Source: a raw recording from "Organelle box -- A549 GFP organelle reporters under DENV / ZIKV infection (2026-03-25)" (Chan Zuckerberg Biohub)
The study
Live A549 human lung adenocarcinoma cells, each well carrying one GFP-tagged organelle marker, were imaged in 3D every 6 hours on a spinning-disk confocal, in Dengue-infected, Zika-infected and two uninfected wells. The collection allows organelle markers and label-free cell structure to be compared between conditions.

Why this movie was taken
It is one of 9 fields of the Dengue well (C5) with this marker, not chosen for what it shows. Left panel: GFP-tagged G3BP1, a marker for stress granules, as a maximum projection that may not span the cells' whole depth. Right panel: label-free phase of the same field, one plane, reconstructed from brightfield. There are only 4 frames, at 0, 6, 12 and 18 h after the first frame; filming began a few hours after virus was added, and no dose is given. Scale: 0.353 µm per pixel. No channel reports which cells are infected. Cells can move, divide or detach unseen between frames. Fluorescence is shown with gamma 0.7 and fixed contrast, so the brightest parts can saturate; bleaching, drift and focus are uncorrected. Fields of one well may overlap and are not independent replicates.

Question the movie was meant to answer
Do the distribution and brightness of G3BP1, and the appearance of the cells in phase, change over 18 h in a Dengue-infected well, and if so, in which cells and when?

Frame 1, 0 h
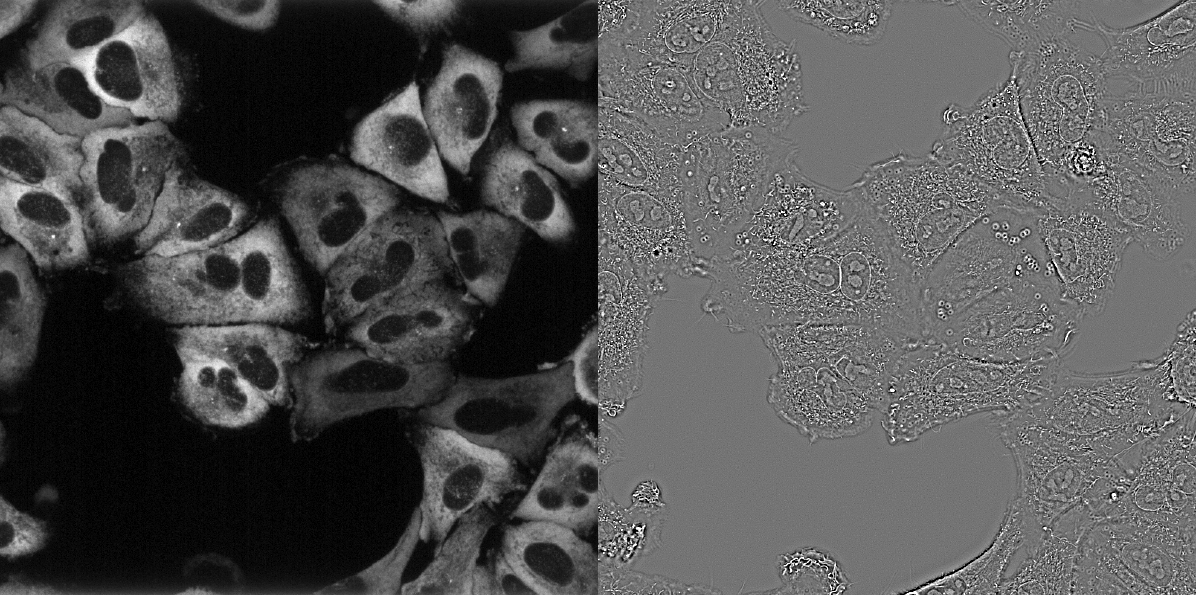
These A549 cells carry G3BP1, an RNA-binding protein that normally circulates through the cytosol. From other work, when stress kinases such as PKR phosphorylate eIF2α and translation initiation stalls, ribosome-free mRNA accumulates and G3BP1 condenses with it into stress granules. Dengue replicates its RNA on remodelled ER membranes, and its double-stranded intermediates can activate PKR. Yet flaviviruses often suppress granule assembly, and dengue's noncoding subgenomic RNA can bind G3BP1 and blunt interferon-induced translation. The movie therefore asks whether G3BP1 condenses, stays dispersed or changes in amount as infection proceeds.

For now the cells look largely unstressed: G3BP1 fills the cytoplasm, is largely excluded from nuclei, and forms no fields of multiple granules. Dimmer patches beside some nuclei are probably crowded with organelles that displace cytosol. A few cells hold one or two tiny bright G3BP1-GFP spots, often near the nucleus; these could be small condensates or tag aggregates, and do not identify infection. G3BP1 level differs between neighbours, most simply through unequal reporter expression. Several cells have paired or lobed nuclei, so that irregularity was already present at the start of filming. In phase, most cells are flat and spread with clear nucleoli, while a few rounded, coarse bodies with little G3BP1 signal are probably dying cells or remnants.

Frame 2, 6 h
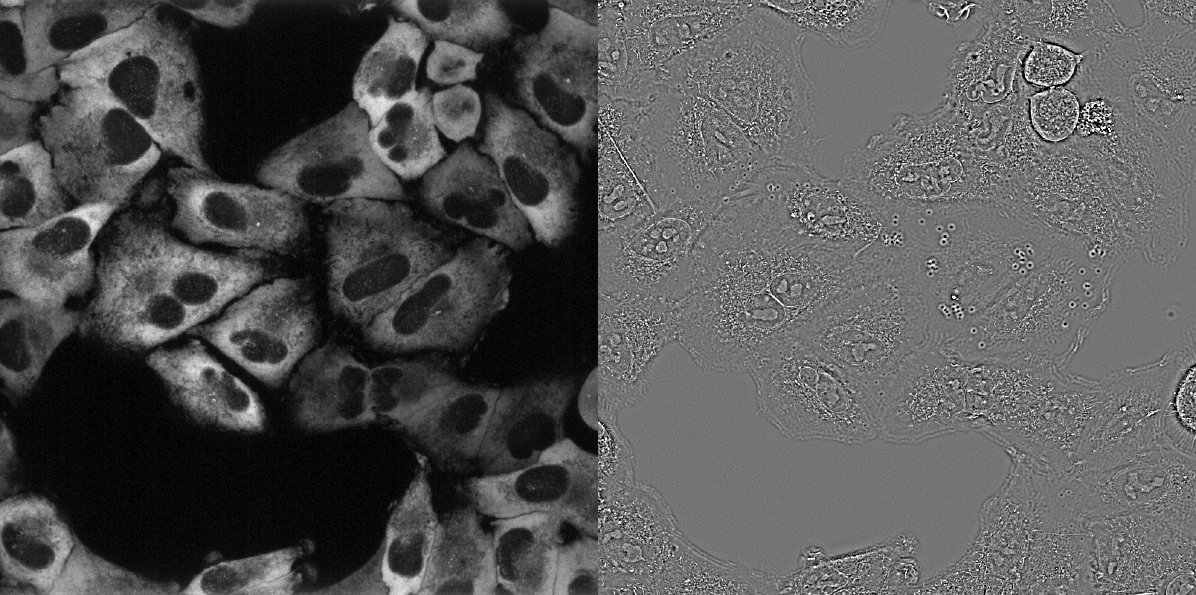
G3BP1 stays dispersed over these six hours, so the reporter shows no widespread stress-granule response. It still fills the cytoplasm and is largely excluded from nuclei, and the few tiny bright spots remain isolated rather than multiplying into granule fields. That fits absent or early infection, or viral suppression of granule assembly; G3BP1 alone cannot separate these, and granules that formed and dissolved between frames would be missed.

Meanwhile the cells have crawled and changed neighbours. A cell with two nuclei, probably the same one seen earlier, has moved and spread without losing its even G3BP1. Near the upper right, two small, rounded cells now sit side by side, smooth-edged in phase and still holding G3BP1. They are probably daughters of a recent division, though the division itself was not captured and rounding before detachment remains possible. The coarse body beside them, with little G3BP1, looks more like a dying remnant. Most other cells remain flat, with no widespread cytopathic change.

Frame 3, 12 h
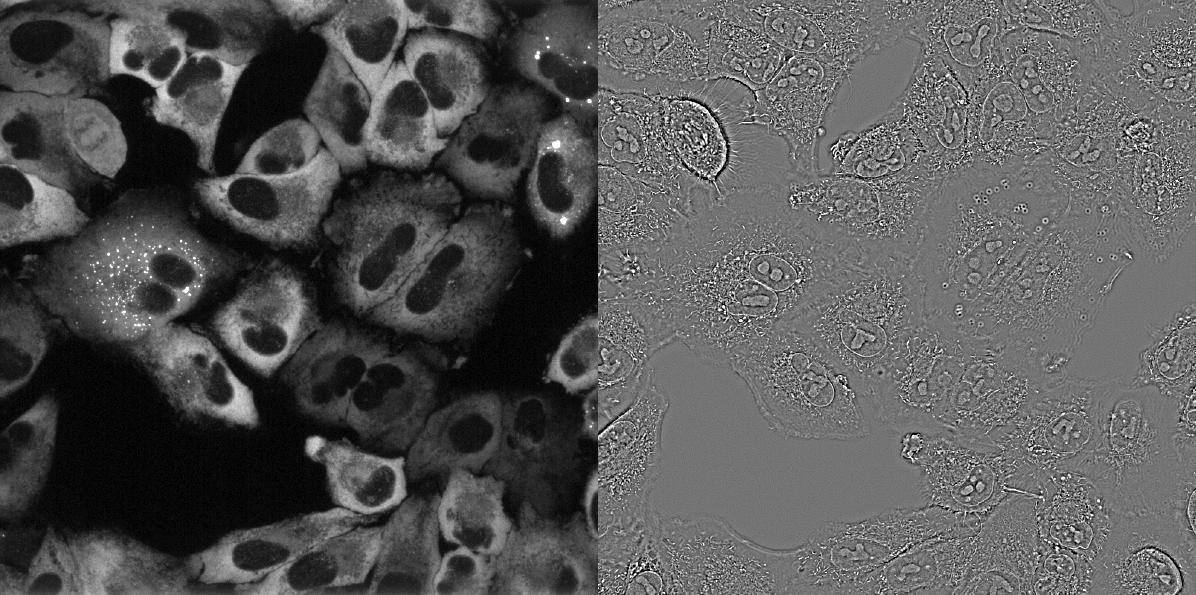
G3BP1 has now condensed, but only in a few cells. The binucleate cell, evenly filled with G3BP1 at 6 h, holds about a hundred small, round condensates, densest around its nuclei, while the dispersed G3BP1 between them has fallen by roughly a quarter and looks smoother. The whole cell keeps nearly the same signal, so G3BP1 has probably been recruited from the cytosol, though thinning of the cell could contribute to the dimming. Two cells near the upper right hold fewer, partly larger clumps beside their nuclei, perhaps from fusion, and a cell cut off by the right edge shows several bright spots.

G3BP1 alone cannot say whether these are stress granules: in A549 cells, dsRNA-activated RNase L makes small, round G3BP1 bodies without needing PKR [PMC7008361]. Most neighbours keep dispersed G3BP1, which argues against a stress shared by the whole well. Viral RNA sensing in individual infected cells is a plausible cause, since dengue often activates RNase L in A549 [PMC8177694], but other single-cell stress is possible, and granule-free cells may still be infected. In phase, the binucleate cell stays spread with clear nucleoli.

At the upper left, a rounded cell is in anaphase: G3BP1 fills it except for two parallel chromosome bands, so division continues here.

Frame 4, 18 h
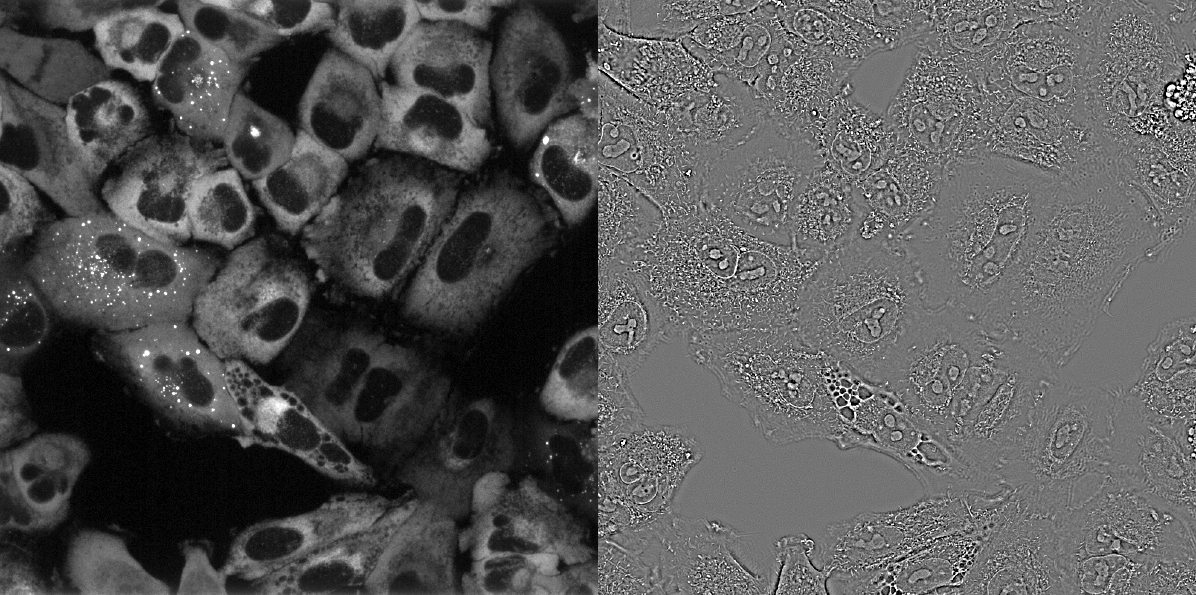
The G3BP1 condensation response is spreading to more cells, now about eight, while most neighbours still lack it. The binucleate cell remains full of condensates, so they have persisted or re-formed over 6 h. The cell touching it, which had only faint specks at 12 h, now holds about thirty small and larger ones in smoother, dimmer cytoplasm, as expected if dispersed G3BP1 is recruited. Cells at the left edge, near the top and in a very dim cell at the lower right also carry many; one cell has a single perinuclear clump, and a clump-bearing cell at the right edge has kept its clumps.

In the binucleate cell, G3BP1 has also risen inside the nuclei, from about a sixth to nearly a third of the cytoplasmic level, which traced condensate-free neighbours do not show. In other work RNase L activation moves G3BP1 into A549 nuclei [PMC9651596], so this leans toward that pathway, although overlying cytoplasm could contribute. The stagger fits viral RNA sensing crossing a threshold cell by cell, but does not prove spread of infection.

Another cell beside this group has filled with vacuoles that exclude G3BP1, without obvious condensates; a second lies at the bottom. Swollen ER or endosomes are possible. At the upper right edge a coarse, probably dying body lies over a ragged patch of G3BP1 that still carries bright spots, probably the condensate-bearing cell seen there before, so condensation may sometimes accompany damage. At the upper left a cell is in metaphase, its chromosome plate a dark bar in uniform G3BP1.

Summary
G3BP1 normally circulates through the cytosol. It condenses with RNA when translation stalls or antiviral RNA sensing reshapes the mRNA pool. At 0 and 6 h these A549 cells kept G3BP1 dispersed and excluded from nuclei, apart from isolated bright spots, while they crawled and changed neighbours. By 12 h a binucleate cell had assembled about a hundred small condensates, and two cells at the upper right held fewer, partly larger ones.

By 18 h the binucleate cell still held condensates and more G3BP1 in its nuclei. Its lower neighbour, which had shown only faint specks, now held about thirty, and about eight cells were positive in all. Most cells remained dispersed. Two cells had filled with vacuoles, and a probably dying body lay over a condensate-bearing patch at the right edge. Cells were dividing at 12 h (anaphase) and 18 h (metaphase), so stress had not stopped division everywhere. This cell-by-cell timing fits dengue RNA crossing a sensing threshold through PKR, RNase L or both, but neither infection nor either pathway was measured.

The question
The movie answers this partly. G3BP1 distribution clearly changes in a minority of cells: dispersed at 0 and 6 h, condensed in about three cells (plus one partly in view) at 12 h, and in about eight at 18 h. Onset is therefore known only to within 6 h. In the binucleate cell, dispersed G3BP1 falls by about a quarter from 6 to 12 h while the cell's total signal changes little, and no consistent change in total G3BP1 is evident; bleaching, thickness and projection prevent a firm comparison. In phase, most condensate-bearing cells stay spread with clear nucleoli, while vacuolation is obvious in two cells at 18 h. Two uninfected fields, one from each control well, show only isolated spots and no comparable granule fields or vacuolated cells through 18 h. A second dengue field shows many granule-bearing cells by 12 h and a third very few, so the response is patchy within the well; a Zika field shows it by 6 h. This ties the response to the infected wells, but each condition is one or two wells and no infection marker links a given cell to virus.

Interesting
First, G3BP1 forms many small round bodies in some cells and a few perinuclear clumps in others. These could be RNase L-dependent bodies versus PKR-dependent stress granules, or different stages of one response. Other work favours the first for the small bodies: in A549, dsRNA produced RNase L bodies and not canonical stress granules unless RNase L was removed [PMC7008361], dengue often activates RNase L [PMC8177694], and RNase L moves G3BP1 into nuclei [PMC9651596], as the binucleate cell suggests. PKR or PERK is not excluded: dengue raised eIF2α phosphorylation from 24 h in A549 [PMC2045667], but not in Huh7 cells, where it also suppressed granules [PMC5225315]. Confidence is moderate. RNase L or PKR knockout and poly(A) RNA and PABPC1 staining would help separate them.

Second, the vacuolated cells lack obvious condensates, though they retain G3BP1 between the vacuoles. This could be a separate route of damage, such as the paraptosis-like vacuolation reported for Zika virus [PMC7508361]. I am confident of the vacuoles but not of their origin. ER and endosome markers with viral NS3 staining would test this.

Third, the two cells followed into condensation were, beforehand, about as bright as neighbours that stayed dispersed, so part of their later dimness is probably a result of recruitment. Bright uninfected cells also form no granule fields. Reporter excess alone therefore seems an unlikely trigger, with moderate confidence. Endogenously tagged G3BP1 with dsRNA staining and frequent imaging could show whether viral RNA predicts onset.

